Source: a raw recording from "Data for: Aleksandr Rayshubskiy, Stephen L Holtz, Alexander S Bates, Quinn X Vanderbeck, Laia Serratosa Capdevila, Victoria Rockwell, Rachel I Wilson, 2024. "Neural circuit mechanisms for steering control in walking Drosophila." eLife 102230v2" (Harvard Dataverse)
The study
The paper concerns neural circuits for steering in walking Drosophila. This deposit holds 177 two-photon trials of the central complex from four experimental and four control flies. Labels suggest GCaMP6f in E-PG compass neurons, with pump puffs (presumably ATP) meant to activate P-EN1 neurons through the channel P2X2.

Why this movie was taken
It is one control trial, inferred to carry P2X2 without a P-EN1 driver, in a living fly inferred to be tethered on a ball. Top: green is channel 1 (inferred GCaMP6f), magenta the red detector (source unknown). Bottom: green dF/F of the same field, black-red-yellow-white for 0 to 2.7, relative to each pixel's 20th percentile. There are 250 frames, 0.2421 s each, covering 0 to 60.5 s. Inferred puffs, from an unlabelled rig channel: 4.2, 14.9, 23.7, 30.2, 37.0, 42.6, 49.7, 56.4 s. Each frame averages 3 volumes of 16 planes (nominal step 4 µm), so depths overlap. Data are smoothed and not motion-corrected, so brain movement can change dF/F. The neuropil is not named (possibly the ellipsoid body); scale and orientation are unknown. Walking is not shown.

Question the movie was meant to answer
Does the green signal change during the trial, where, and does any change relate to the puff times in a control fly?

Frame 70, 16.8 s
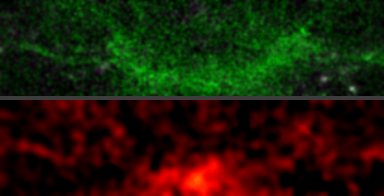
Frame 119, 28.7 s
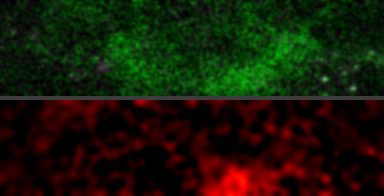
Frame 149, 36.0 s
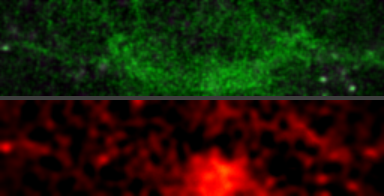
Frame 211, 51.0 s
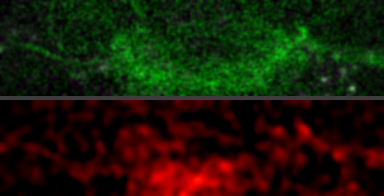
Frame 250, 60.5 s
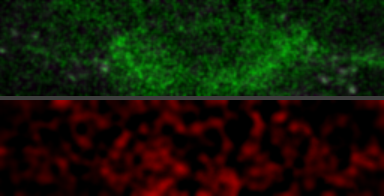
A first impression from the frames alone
Seven of eight inferred puffs arrive when a bump is already at one ring position. Seen: strong bouts start near 13, 21, 28.5, 36, 41.5, 48.5 and 54.5 s, and the inferred puffs at 14.9, 23.7, 30.2, 37.0, 42.6, 49.7 and 56.4 s each fall inside one. Every bout reaches half height before its puff. Inference: a puff cannot cause a rise that precedes it, so the onsets are endogenous, and the puffs may have been triggered by heading, walking or an experimenter watching the signal. Alternatives are a constant clock offset, or chance overlap made easier because both bouts and puffs recur every 6-9 s. My notes record that only two of eight puffs met a bump in another trial of this fly, so this is not a fixed rule. It matters because state-dependent puff times would bias any puff-triggered average, even in controls.

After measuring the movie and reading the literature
Control-fly puffs landed on an already active compass
In one control fly's trial, seven of eight puffs came 0.8 to 2.5 seconds after a patch of compass-neuron activity had already appeared at one spot; the other two control trials that could be tested did not show this, so hand-timing by the experimenter (a practice the source paper describes) is the likeliest cause but chance is not excluded.

The fly's compass neurons (E-PG cells, inferred from the label) carry a patch of activity, the bump, that moves around a ring as the fly turns. In this control trial the bump visits the right base of the visible arc seven times, and 7 of 8 logged puffs come during those visits. I confirm this. At 25% of maximum the visits fill 29% of the movie, and half-rise comes 0.8-2.5 s before the puff in 7/7. The 23.7 s puff comes on the falling flank, and signal is past its peak at 5 of the 7. Image shifts, depth averaging and the percentile baseline do not explain these leads.

What could not be tested comes first: there was no trigger log, no walking record, and only 6 of 177 trials were opened. So the cause of the timing is untested. What went against a general rule is clear: 0 of 2 other testable control trials show the lock, including trial 13 of the same fly; fly 03 is too dim.

A puff cannot cause a rise that came before it, so each onset is independent of its own puff. A large clock error is unlikely, because in experimental fly 17 the right base half-rises 0.18-0.37 s after 6/6 puffs. In that movie the left lobe is also active within a second before 6/6 puffs, so the analysis can see both a waiting bump and an evoked jump.

The paper offers an ordinary reason. The bump tended to jump to one place, so injections were 'manually timed' to maximise the jump, and controls had 'the same type of experiment'. That this control trial was puffed by watching the bump is my inference, at about 55%. Two supports failed: the match of puff and bout intervals (r=0.70, P=0.12) is what random placement within bouts would give, and puff intervals are just as irregular in the unlocked trial 13. They are also shorter than the stated 15-25 s. Chance stays at about 32%: shift tests give P=0.013-0.023 in a trial chosen for standing out.

More surprising would be an effect of the puff without the P-EN1 driver. Activity shifts left within 2 s of 7/7 in-bout puffs and returns 4.6-6.3 s after the puff in 6 of 7 cycles. But in trial 13 the return takes 0.9-8.3 s, and most bouts there end without a puff. About 5%.

The first reader's worry is sound in principle. The bump looks fairly steady in the second before all seven in-bout puffs (centroid SD 2.3-7.1 px on a roughly 200 px arc) and then moves 38-69 px, so such departures might pass for jumps in a control. Pixels were not converted to the authors' sectors, so whether their filter removes them is untested. They call control jumps coincidental. This is a methods note largely explained by the source, not new biology.

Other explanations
1. Chance overlap of two roughly 7 s rhythms, about 32%. For: P=0.013-0.023 in one picked trial; 0 of 2 other testable control trials agree. Against: seven cycles with unequal intervals; interval shuffle P=0.003. Needs all 177 trials.

2. Puffs entrain the bump, which returns about 5-6 s later, about 5%. For: puff to next rise is 4.6-6.3 s in 6 of 7 cycles (SD 0.69 s), nearly as tight as rise to puff (SD 0.55 s). Against: the first cycle is 9.3 s (SD over all seven 1.55 s); in trial 13 the interval ranges from 0.9 to 8.3 s.

3. Puffs timed on walking, about 5%. Not testable here.

4. Clock offset, about 2%. Against: it would have to reach 0.8-2.5 s; fly17 responses start within 0.4 s of the logged pulse in 6/6; Methods report triggers on one NI-DAQ board.

5. Motion or focus artefact making the bouts, about 1%.

Separate and compatible with any of these: the puff ends the bout or drives the bump away. For: the activity centroid shifts left by 38-69 px within 2 s in 7/7 in-bout puffs. Against: signal is past its peak before 5 of 7 of those puffs; puff to half-fall scatters from -0.25 to +1.38 s; bout duration does not depend clearly on puff lag (r=0.46, P=0.30); most trial 13 bouts end without a puff. Not established.

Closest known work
PMC12279373 (source, opened in parts) is the nearest: same dataset, and it states manual, bump-dependent puff timing. It differs in giving 15-25 s intervals and no phase lock for controls. What is left as new is only a count for one control trial (7 of 8 puffs during a bump at one position), not repeated in 2 other testable control trials.

PMC10881397 (passages opened): ATP/P2X2 iontophoresis into the protocerebral bridge with controls, in PFL2 cells; the passages read do not describe bump-dependent hand timing.

PMC10881393 (passages opened): EPG and FC2 bumps with virtual rotations; no ATP puffs in these passages.

PMC5440168 (search result only, not opened): turn-excited neurons that update the compass.

Green et al. 2019, cited by the source for the PEN1 method, was not found in the searches and not opened.

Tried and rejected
- Interval correlation as evidence for bump-watching: r=0.70, P=0.12, and random placement within bouts gives the same. Dropped.
- Irregular intervals as evidence for bump-watching: same CV in unlocked trial 13. Dropped.
- Red-channel puff artefact as an independent clock: none consistent in five regions.
- Brain motion as the source of bouts: rejected on size, duration and locality, though motion is above chance at bout onsets.
- Puff-caused fall: puff to fall is no tighter than rise to puff or bout duration (SD 0.52, 0.55, 0.43 s).
- Fly03 trial 6: maximum dF/F 0.14, uninformative.
- Literature searches found nothing closer.

